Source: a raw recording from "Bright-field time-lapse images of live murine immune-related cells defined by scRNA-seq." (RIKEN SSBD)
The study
Single live mouse cells were filmed, then isolated by an automated cell picker and profiled by single-cell RNA sequencing, which gave each cell its type. One set covers three cell lines (T cell, leukemia, hematopoietic progenitor); the other covers primary CD4+ T, CD8+ T and B cells from blood.

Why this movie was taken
It is one of many in a collection pairing each cell's images with its sequenced type; it was not chosen for any event. It shows one cell assigned to the leukemia line, from the three-line set, imaged as a mixture (inferred from the file name). Bright field, one focal plane, 20x objective, no fluorescent marker; brightness is optical contrast and depends on focus. 30 frames, 1 min apart, 0 to 29 min. The field is 32 x 32 µm, 0.08 µm per pixel after 4x enlargement from 100 x 100 pixels, so fine detail is limited. Contrast is fixed; no frames were dropped or averaged. The crop appears re-centred on the cell in each frame (inferred), so travel cannot be read, and debris may shift because the crop moves. No treatment or control is recorded; medium, temperature and substrate are unknown.

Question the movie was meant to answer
No specific question is recorded; what can be seen of this cell's outline, shape and internal texture over 29 min, and does any of it change?

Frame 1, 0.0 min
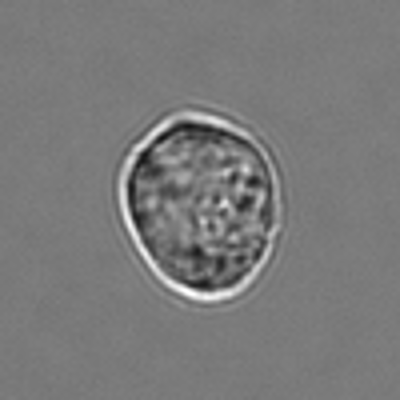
This is a single mouse leukemia cell, assigned to that line by sequencing after filming, and it appears alive and intact. Cells of this kind generally grow unattached or loosely attached. A contractile actin cortex beneath the membrane pulls them toward a sphere, while local cortical weakening or actin assembly can push the surface outward. A large nucleus typically fills much of the cell, leaving limited cytoplasm for mitochondria, lysosomes and other vesicles. Here the cell is about 12–13 by 15 µm and slightly ovoid, with a blunt corner at one end and a small notch on one flank, so its cortex is not under perfectly even tension.

A continuous, sharp refractive edge suggests an unbroken membrane, and no blebs or swelling suggest that it is dying. Small, high-contrast granules crowd one side, probably organelle-rich cytoplasm; the smoother, blurrier opposite side may overlie the nucleus, but no nuclear boundary can be resolved without a label and in one focal plane. No cleavage furrow or condensed chromosome plate is evident, although cell-cycle stage cannot be assigned.

Nothing is being applied to the cell as far as is recorded, so the movie tests how much its cortex and organelles rearrange spontaneously over 29 minutes.

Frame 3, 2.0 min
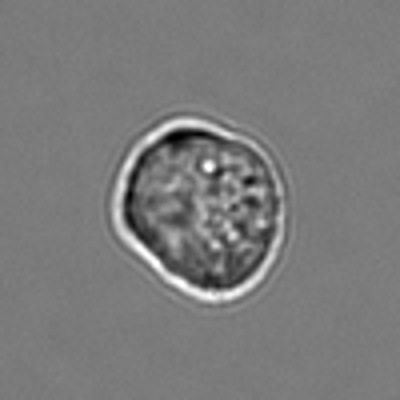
The cell is remodelling its cortex within minutes: the smoother side opposite the granules pushes out into a broad shoulder, while the flank between that shoulder and the far pole straightens and dips slightly inward. The cell widens by just under 1 µm and shortens a little, and a shallow dip forms beside the blunt end. The notch on the granular flank had largely smoothed out by 1 min, so it was transient. Uneven actomyosin tension, with cytoplasm pressed toward softer cortex, would act at this speed; local actin assembly is another possibility. A slight tilt of the cell could contribute, but the granules stay on the same side, which argues against a large roll.

Within that crowd, individual granules shift from minute to minute, probably through motor transport and random jostling. The compact bright body near the blunt end at 2 min is probably a refractile vesicle or lipid droplet that moved into focus, rather than one newly made.

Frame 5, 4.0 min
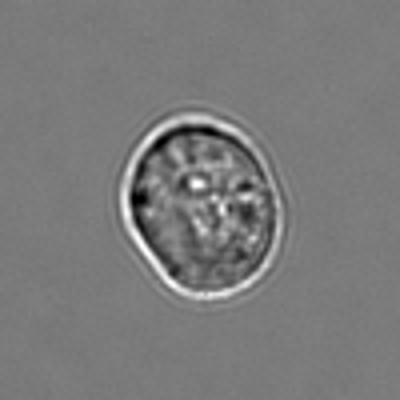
The cell folds its flank inward and then largely releases it within about two minutes, so its cortex is remodelling reversibly rather than extending a stable protrusion. The shallow dip between the shoulder and the far pole deepens into a clear notch at 3 min, while the dip beside the blunt end smooths out. By 4 min the notch has opened into a nearly straight flank, the shoulder has drawn in and the cell is about 0.8 µm narrower, an even ovoid close to its starting width. A brief local rise in actomyosin tension, followed by relaxation and cytoplasmic pressure pushing the surface back out, would fit; a small rotation could also carry the notch out of profile.

The granules remain on the same side, though less crisply resolved. The bright body, if it is the same one, dims at 3 min, brightens again and lies roughly 1.5 µm farther inward, probably moving through the focal plane as the cytoplasm rearranges.

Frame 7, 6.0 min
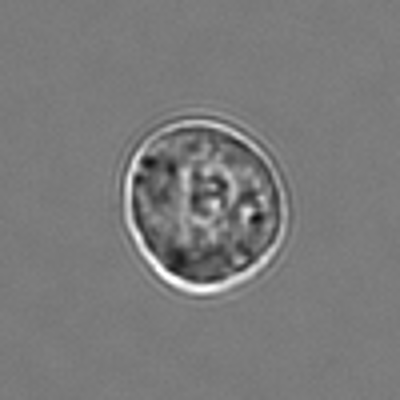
The cell keeps shifting its bulges around the cortex and returns to a more compact, slightly rounder profile. By 5 min the granular flank pushes out into a blunt corner and the long axis shortens, but the cell stays ovoid, about 14 by 12 µm, with its axis tilted toward that corner. By 6 min the corner has drawn back, the axis has largely swung back, and the straight flank opposite has begun to curve outward. Cytoplasmic pressure displacing softer cortex, followed by renewed actomyosin tension, would explain such a short-lived bulge; no protrusion persists.

The interior changes more than before: a smaller, fainter bright body lies about 1 µm from its earlier place at 5 min, and none can be matched to it at 6 min. Curved and linear contours several µm long then replace much of the fine central granularity. They could mark folded nuclear surface or clustered vesicles, but a thinner edge suggests that focus or cell height also changed. Dark spots now appear on the formerly smooth side, so rotation is harder to dismiss than I argued at 2 min.

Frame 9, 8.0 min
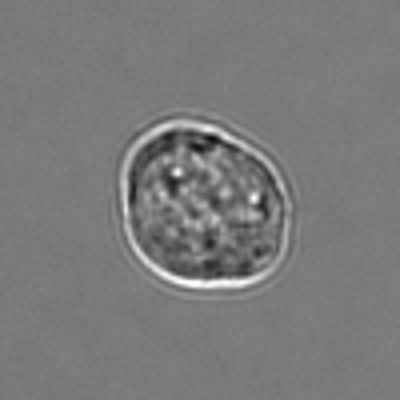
The cell keeps redistributing tension around its cortex, letting one region round out as others flatten. The formerly straight flank toward the far pole fills outward by 7 min and stays rounded at 8 min. The granular flank flattens at 7 min, then bows out near the far pole as the flank beside the blunt end straightens, with a faint dip. The cell stays ovoid, about 14.5 by 12.5 µm at 8 min, but its long axis now runs obliquely toward the new bulge, so the elongation is redirected rather than lost. Local actomyosin contraction pressing cytoplasm toward softer cortex would fit, although rolling could turn the profile similarly.

The long internal contours break up into fine granules by 7 min, which weakens the folded-nucleus idea and favours transient vesicle alignment or a changed focal plane. By 8 min granules occupy much of the interior, leaving a thin, granule-poor crescent beneath the cortex on the formerly smooth side and around the blunt end, probably peripheral cytoplasm. Two compact bright bodies stand out, probably vesicles or lipid droplets, but minute-spaced frames cannot link them securely to earlier ones.

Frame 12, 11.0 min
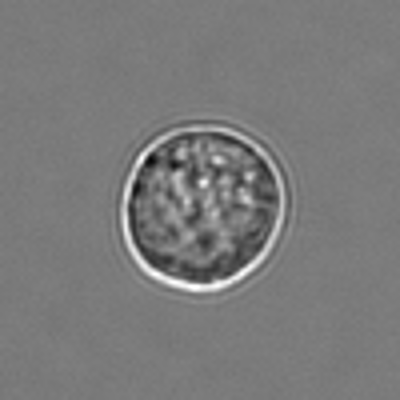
The cell evens out tension around its cortex and pulls itself into its roundest shape so far. The dip beside the blunt end fills by 9 min, while the flank between the smooth side and the far pole flattens again. At 10 min the outline still has weak corners, and by 11 min it is almost circular, about 13 µm across, with only slight flattening near the far pole. More uniform actomyosin tension would favour this shape, and a slightly smaller profile could mean the cell is taller, though rolling could also contribute. Mitotic rounding is not supported: no chromosome plate is visible, and earlier rounding proved temporary.

The granule-poor crescent near the blunt end breaks up by 10 min, so it was not a fixed cytoplasmic layer. Granules now concentrate toward that end and the granular flank, leaving more even texture toward the far pole. Organelle flow or cell rotation could do this. At 10 min a thinner edge and coarser bright bodies also suggest a focus change, so those bodies need not be larger vesicles.

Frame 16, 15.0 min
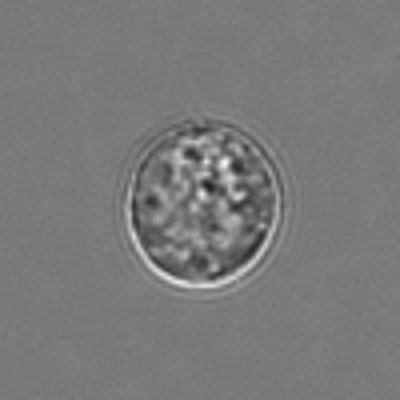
The cell enters a quieter phase: its cortex holds a compact, slightly ovoid shape, while the organelles beneath it keep rearranging. It narrows from almost 13 µm to about 12 µm by 13 min while its length stays near 13 µm, then changes little. The granule-rich end briefly tapers between straighter flanks at 13 min and rounds again by 15 min. Fairly even actomyosin tension would allow only such small, reversible deformations; the thinner edge makes any volume loss doubtful.

Inside, bright granules regroup every minute, and at 14 min a row of dark bodies extends from the granule-rich end to the cell centre, then partly breaks up. These are probably vesicles or other organelles carried by motors and cytoplasmic flow, since contrast can reverse with focus. The edge fades most at the granule-rich end yet stays strong opposite, suggesting a tilt or uneven cell height. The tiny irregularities there at 15 min are too faint to call blebs.

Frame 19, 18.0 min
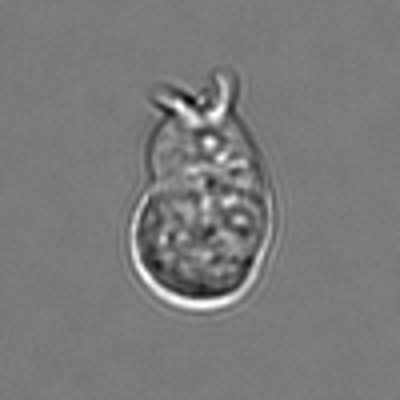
The cell breaks its near-round symmetry and polarises, pushing its granule-rich end into a distinct lobe tipped with projections. It is only slightly elongated at 16 min. It then tapers to about 15 by 11 µm by 17 min and reaches roughly 18–19 µm, including the projections, at 18 min. The two curved projections, each 3–4 µm long, are probably actin-driven ruffles or lamellar folds seen edge-on; their width and curvature fit thin filopodia less well.

A notch on one flank and a faint arc across the cell separate the roughly 9 µm wide lobe from the rounded, 11 µm wide rear. Actomyosin contraction there could press cytoplasm forward, and granules inside the lobe show it is not an empty bleb. The strong rear edge and weaker lobe edge suggest uneven height. Division is unlikely, given the one-sided notch and no visible chromosomes. The faint irregularities at 15 min may have been early activity at this end.

Measured against the faint background texture, the rear edge stays within about 1 µm of the same place from 16 to 18 min while the front advances about 5 µm. The cell is therefore extending a front from a stationary rear, not yet carrying its whole body along.

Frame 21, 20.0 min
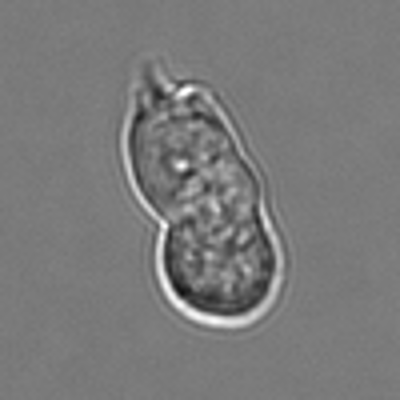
The cell strengthens its polarity by moving cytoplasm through a waist into the front lobe. Excluding the projections, the lobe lengthens from about 6 µm to 8 µm by 19 min and about 10 µm by 20 min, while the rear narrows from 11 to 10 µm. Granules run continuously through the waist, so the lobe is filled with organelle-bearing cytoplasm. Contraction of rear cortical actomyosin, with actin assembly at the tip, probably drives this. Relative to the background the rear tip stays put while the front keeps extending, as if the rear were anchored. The front also begins to turn: by 20 min the long axis has swung about 20° from its direction at 19 min.

The waist holds at about 8 µm rather than closing, further weakening the case for division. The two curved projections give way to a short, blurred tuft by 19 min and a tapered pair at one front corner by 20 min, on the side toward which the cell is turning, suggesting rapid ruffle turnover. The lobe's edge contrast reverses at 19 min and matches the rear at 20 min, probably because the lobe moved in height to lie level with the rear.

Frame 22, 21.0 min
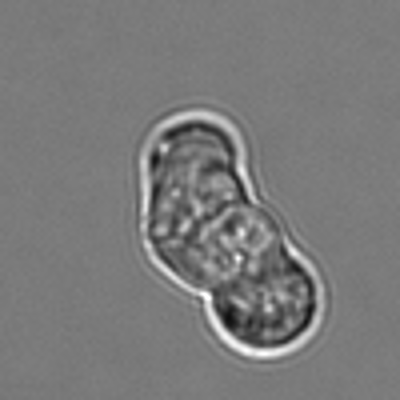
The cell keeps moving its contents forward through the waist, so the rear shrinks while the front gains length. From the waist, the rear now extends about 7 µm, down from 9 µm, and the front about 13 µm, up from 10 µm, while the waist narrows only slightly to about 7.5 µm. Rear actomyosin contraction squeezing cytoplasm past a persistent constriction would produce this, and the unequal, changing halves again argue against division.

The tapered projections are gone from view, and the front now ends in a smooth dome about 8 µm wide, with relatively few granules at its tip. The ruffles were probably withdrawn or absorbed as pressure rounded the front; faint arcs inside the dome could be cortical folds, but focus could also produce them.

A second, shallower indentation behind the dome and a bulge opposite bend the cell, suggesting uneven cortical tension. A curved contour crosses the middle, perhaps a membrane fold or nuclear edge, but without a label it cannot be identified.

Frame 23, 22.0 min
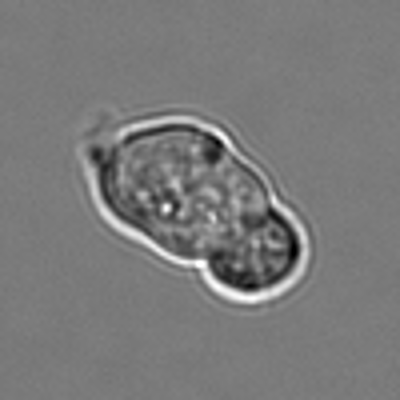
The cell turns by withdrawing its old front and pushing out a new one from the adjoining flank, while its rear keeps emptying through the waist. Measured against the background, the dome of 21 min draws back about 4 µm and the flank beside it advances about 3.5 µm, so the long axis swings about 30° within a minute. The rear end moves only about 1 µm, so the cell pivots on a nearly stationary rear. The bend disappears because front and rear now lie in line. Local loss of actin support or higher cortical tension at the old tip, with assembly at the new one, would produce this.

The rear shortens from about 7 to 6 µm and narrows slightly, to about 8.5 µm, while the waist stays at 7.5–8 µm and the front broadens from about 8 to 10 µm. Contents therefore seem to pass a constriction that does not tighten, as expected if rear actomyosin drives cytoplasm forward. The shrinking rear resembles the uropod of crawling leukocytes.

Ruffling resumes: a small, dense tuft with a faint veil about 3 µm long projects from a corner of the new front, probably an actin-driven ruffle partly out of focus. The curved contour across the middle is no longer identifiable, which favours a transient fold or focus effect over a stable nuclear edge.

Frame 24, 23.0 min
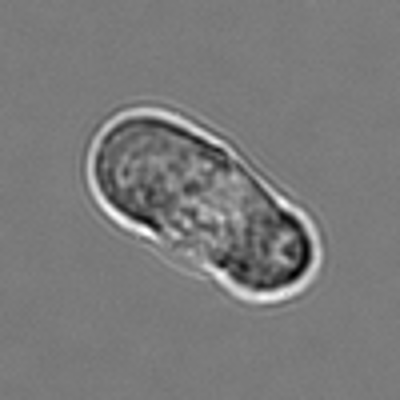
The cell now moves as a whole: against the background its centre shifts about 4 µm toward the front in one minute, the front tip advancing 4–5 µm and the rear following by about 3 µm. Until now the rear had stayed almost in place, so it has probably released whatever held it. The cell also smooths its lobed body into a capsule. The tuft at the front corner disappears and the front becomes a smooth dome, narrowing by about 1 µm while the whole cell lengthens by roughly 1 µm. The waist stays near 8 µm, but the sharp notch opens and the opposite flank straightens. A smooth, pressure-driven front would fit so fast an advance without visible ruffles.

Where the notch was, the strong refractive edge is missing for about 5 µm, replaced by a faint, thin outline with granules just inside it. This is probably a shallow bleb or thin lamella pushed from softened cortex, though a focus difference could weaken that edge. No contents spill out, so rupture is unlikely.

The rear stays about 6 µm long, so the forward emptying described at 22 min has paused rather than continued steadily.

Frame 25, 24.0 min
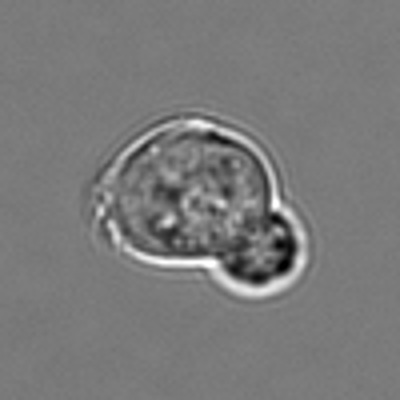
The cell halts its advance, shortens abruptly and gathers most of its contents into a broad front, leaving a small, knob-like rear. Its length falls from about 20 µm to 17 µm, while the front widens from roughly 9–10 to 12 µm and the rear shrinks to about 5 µm long and 7 µm wide. Against the background its rear end moves forward about 1.5 µm while the front tip gains nothing and draws back slightly, so the rear catches up and the front swells sideways. Uropod retraction in crawling neutrophils looks similar and depends on RhoA and myosin-driven contraction [PMC3808352]; rear actomyosin probably does the same here.

Indentations now face each other at a neck about 7 µm wide, so the smoothing at 23 min was a brief interlude. Granules still run through the neck and the halves grow more unequal, which again argues against division. Dark bodies crowd the rear cortex, probably packed organelles; lysosomes gather in the uropod of other motile leukocytes [PMC8184920].

The missing flank edge is strong again and its faint veil is gone, so any bleb or lamella there retracted and the membrane is intact. Ruffling probably resumes at the front, where a beaded, folded margin appears.

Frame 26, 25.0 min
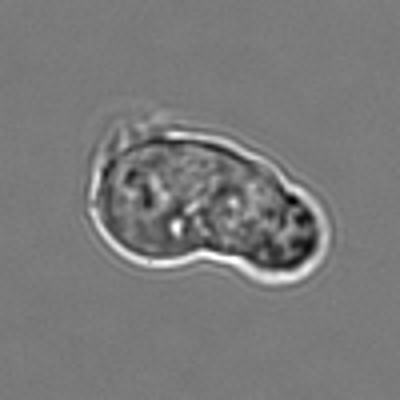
The cell resumes its advance by extending the front from a stationary rear. Its length rises from about 17 to 19 µm as the front narrows by roughly 1 µm, and against the background the front tip gains about 2 µm while the rear end does not move. The rear therefore relaxes without slipping back, and the knob of 24 min was a temporary squeeze rather than the start of completed tail retraction. The sharp paired indentations open into a smoother taper, and a shallower dip now lies farther forward on one flank, about 10 µm from the rear tip. Actomyosin tension probably eased at the old neck and rose farther forward; a small rotation could contribute. Dark bodies still mark the rear cortex but are less tightly packed, and granules run continuously between rear and front.

The cell also shifts its ruffling around the front: the beaded margin at the tip is now smooth, while faint folds and a veil 2–3 µm long rise from the neighbouring corner. These are probably short-lived, actin-driven ruffles partly out of focus. Front-rear polarity therefore persists even as the constriction and ruffles relocate.

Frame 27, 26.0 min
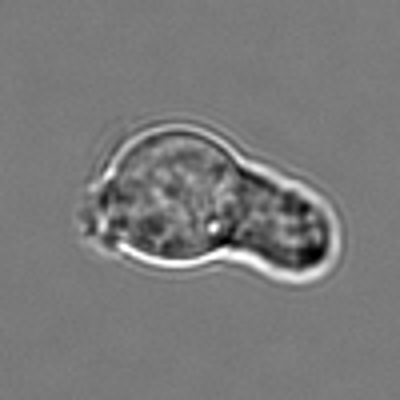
The cell tightens a new ring of tension farther forward, turning the shallow one-sided dip of 25 min into a true neck. The dip deepens and a matching indentation appears on the opposite flank, so the body there narrows from nearly 9 µm to about 7 µm. Actomyosin probably contracted around the circumference. The ring now sits about 9 µm from the rear tip, compared with 5 µm at 24 min, so it encloses a longer rear, while the front rounds up to about 11 µm wide. Dark bodies stay packed at the rear cortex, and granular cytoplasm still spans the neck. A bright body lies just ahead of the neck and may be the one seen there at 25 min.

The cell also moves its ruffling again: the folds at the front corner are gone, and a dense, beaded tuft about 2–3 µm long interrupts the refractive edge at the tip. It is probably new actin-driven folding, though small blebs are possible.

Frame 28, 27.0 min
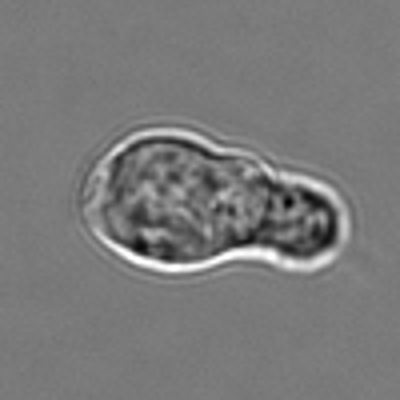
The cell pushes its body forward through a constriction that hardly moves. Against the background the whole cell advances about 3 µm, front slightly faster than rear, while the neck shifts only about 1 µm. The tightest point therefore lies nearer the rear tip, about 6–7 µm away instead of 9 µm, and more of the body belongs to the front. The neck is still near 7 µm wide, leaving a knob like that of 24 min. A ring of actomyosin anchored to something outside the cell would stay put like this; so would a ring carried rearward in the cortex as fast as the cell moves forward. One flank keeps a shallow dip farther forward, with a small bulge between it and the new notch, so tension is uneven around the neck.

Granular cytoplasm bulges toward the knob, ending at a dark curved contour across the neck. This may be a cortical fold or a nuclear edge; granules beyond it argue against division.

The beaded tuft gives way to a smooth cap about 2 µm deep, so the ruffles or blebs there were short-lived. A faint, thin line now trails from the rear tip, probably a retraction fibre or membrane tether drawn out as the rear leaves its attachment. The bright body is no longer identifiable, perhaps having moved out of focus.

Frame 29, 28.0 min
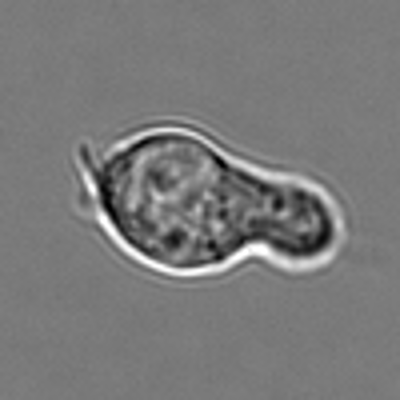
The cell raises a new thin sheet at its front while it advances another 2.5 µm and gathers its body into a rounder front and a smooth, tapering rear. The shallow cap of 27 min is gone. In its place a sharp, blade-like projection runs along the tip, its free end extending about 3 µm past the body, with a faint tuft beside it. This is probably an actin-driven lamella or ruffle seen edge-on, perhaps the cap's membrane folded upward, and it resembles the projections of 18 min.

Without the projection, the body shortens by roughly 1 µm as the front rounds to more than 11 µm wide. One flank loses its small bulge and notch and becomes a nearly straight taper, while the opposite notch sharpens, leaving a neck of about 6 µm. Cortical tension has probably become lopsided around the neck, which now moves forward with the cell instead of staying in place. A faint line still trails from the rear tip, probably the same tether, so the rear is being pulled off its attachment.

The dark contour across the neck is no longer identifiable, favouring a transient fold over a nuclear edge. Curved contours in the front could be nuclear or cortical, but this cannot be settled without a label.

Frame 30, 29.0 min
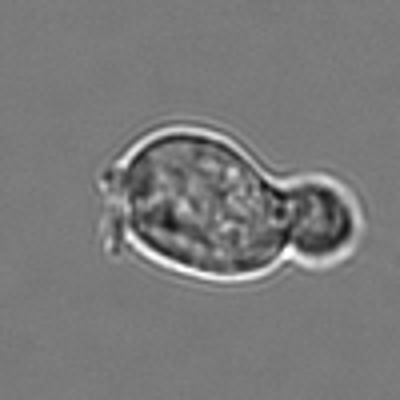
The cell squeezes its rear further into a small knob, in the tightest neck seen so far, while advancing another 3 µm or so. The flank that had straightened at 28 min now indents opposite the existing notch, narrowing the neck from about 6 to 5 µm, while the rear shortens from about 7 to 6 µm and the front lengthens by nearly 1 µm. Actomyosin tension probably became circumferential again and pushed contents forward, as in a uropod, though the knob of 24 min relaxed within a minute. The neck is still open and the halves very unequal, so division remains unlikely. Front and rear now advance at about the same rate, so the rear is no longer left behind.

The blade at the tip breaks into beaded tufts spread over about 7 µm, interrupting the refractive edge; these are probably collapsing or renewed actin ruffles, with small blebs possible. The front's curved contours give way to granules, which weakens a nuclear reading.

Over 29 min, the cell went from shifting, near-round shapes to a persistent front-rear polarity with rapidly renewed ruffles and a relocating neck, and it crawled about 21 µm toward its front in the last 10 min. What triggered this is unknown.

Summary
This leukemia cell is probably shaped by its actomyosin cortex squeezing cytoplasm and by actin assembly pushing the membrane outward; neither was labelled. From 0 to 8 min the cell stays slightly ovoid and makes shallow bulges and dips that reverse within one to three minutes. It becomes almost circular at 11 min, about 13 µm across, and holds a compact shape through 15 min while its granules keep rearranging; it stays within about 1.5 µm of its starting place. By 17–18 min it breaks symmetry, with its granule-rich end becoming a lobe tipped with projections. Granular cytoplasm fills this front through an open waist while the rear shrinks but hardly moves (18–22 min). At 22 min the cell turns, withdrawing one front and extending another beside it, then moves off as a whole (23 min). It then crawls in steps: the rear catches up and the front swells (24 min), the front extends from a still rear (25 min), and from 27 min both advance together at 2.5–3.5 µm per minute. The neck jumps forward at 26 min, stays almost in place as the body passes through at 27 min, and tightens to about 5 µm by 29 min. Probable ruffles come and go at the front throughout, so polarity outlasts the structures that express it, much as in crawling leukocytes.

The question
The movie answers clearly for outline and shape, and partly for internal texture. The cell changes from a slightly ovoid body (0 and 8 min) through a nearly circular one (11 min) to a lobed, waisted form (21 min), and ends with a broad front, tufted tip and small rear knob (29 min). Its edge is mostly continuous, with local interruptions at projections and at the flank at 23 min, and no sign of rupture. Granules rearrange throughout, and dark bodies crowd the rear at 24–26 min. However, focus, cell height and rotation also alter texture, so nucleus and organelle types cannot be identified. Travel can be read after all, because faint background texture shifts as the crop follows the cell: the cell moves about 21 µm toward its front between 19 and 29 min. Slow stage drift could add to this, but no lasting drift appears in the first 15 min. Adhesion is only suggested, by the stationary rear and a faint line trailing from it at 27–28 min, and the trigger for polarity is unknown.

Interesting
1. The cell polarises after a quiet, rounded phase, with no recorded stimulus, and starts to crawl. This could be spontaneous symmetry breaking, or delayed attachment or contact with an unseen cue. Two other cells of this line, in other movies of the collection, already carry a rear knob and front ruffles, and one of them later rounds up, so the line may switch between states by itself. Spontaneous front-tail polarity is also known in rat Walker carcinosarcoma cells [PMC1978012]. The shape change is certain, its cause is not. Longer uncropped movies, adhesion imaging and uniform medium on adhesive versus non-adhesive surfaces would help.

2. The neck relocates and reopens while the front and rear persist, and from 26 to 27 min it shifts only about 1 µm while the cell advances about 3 µm. A ring could be anchored to the dish, carried rearward in flowing cortex, or formed around a nucleus that deforms the body as it passes. I am fairly confident of the near-stationary neck over that one minute, and unsure of the mechanism. Myosin and nuclear labels, plus myosin or ROCK inhibition, would separate these.

3. The front-rear axis turns by roughly 80° between 19 and 29 min, mainly in steps at 20, 22 and 26 min, if the crop was not rotated. At 22 min the old dome withdraws about 4 µm while the neighbouring flank extends about 3.5 µm and the rear stays nearly put. The cell therefore steers, at least then, by replacing its front rather than by turning rigidly. I am fairly confident of the turn, and only moderately of what sets the new direction. Fast actin imaging would show whether ruffles choose it.

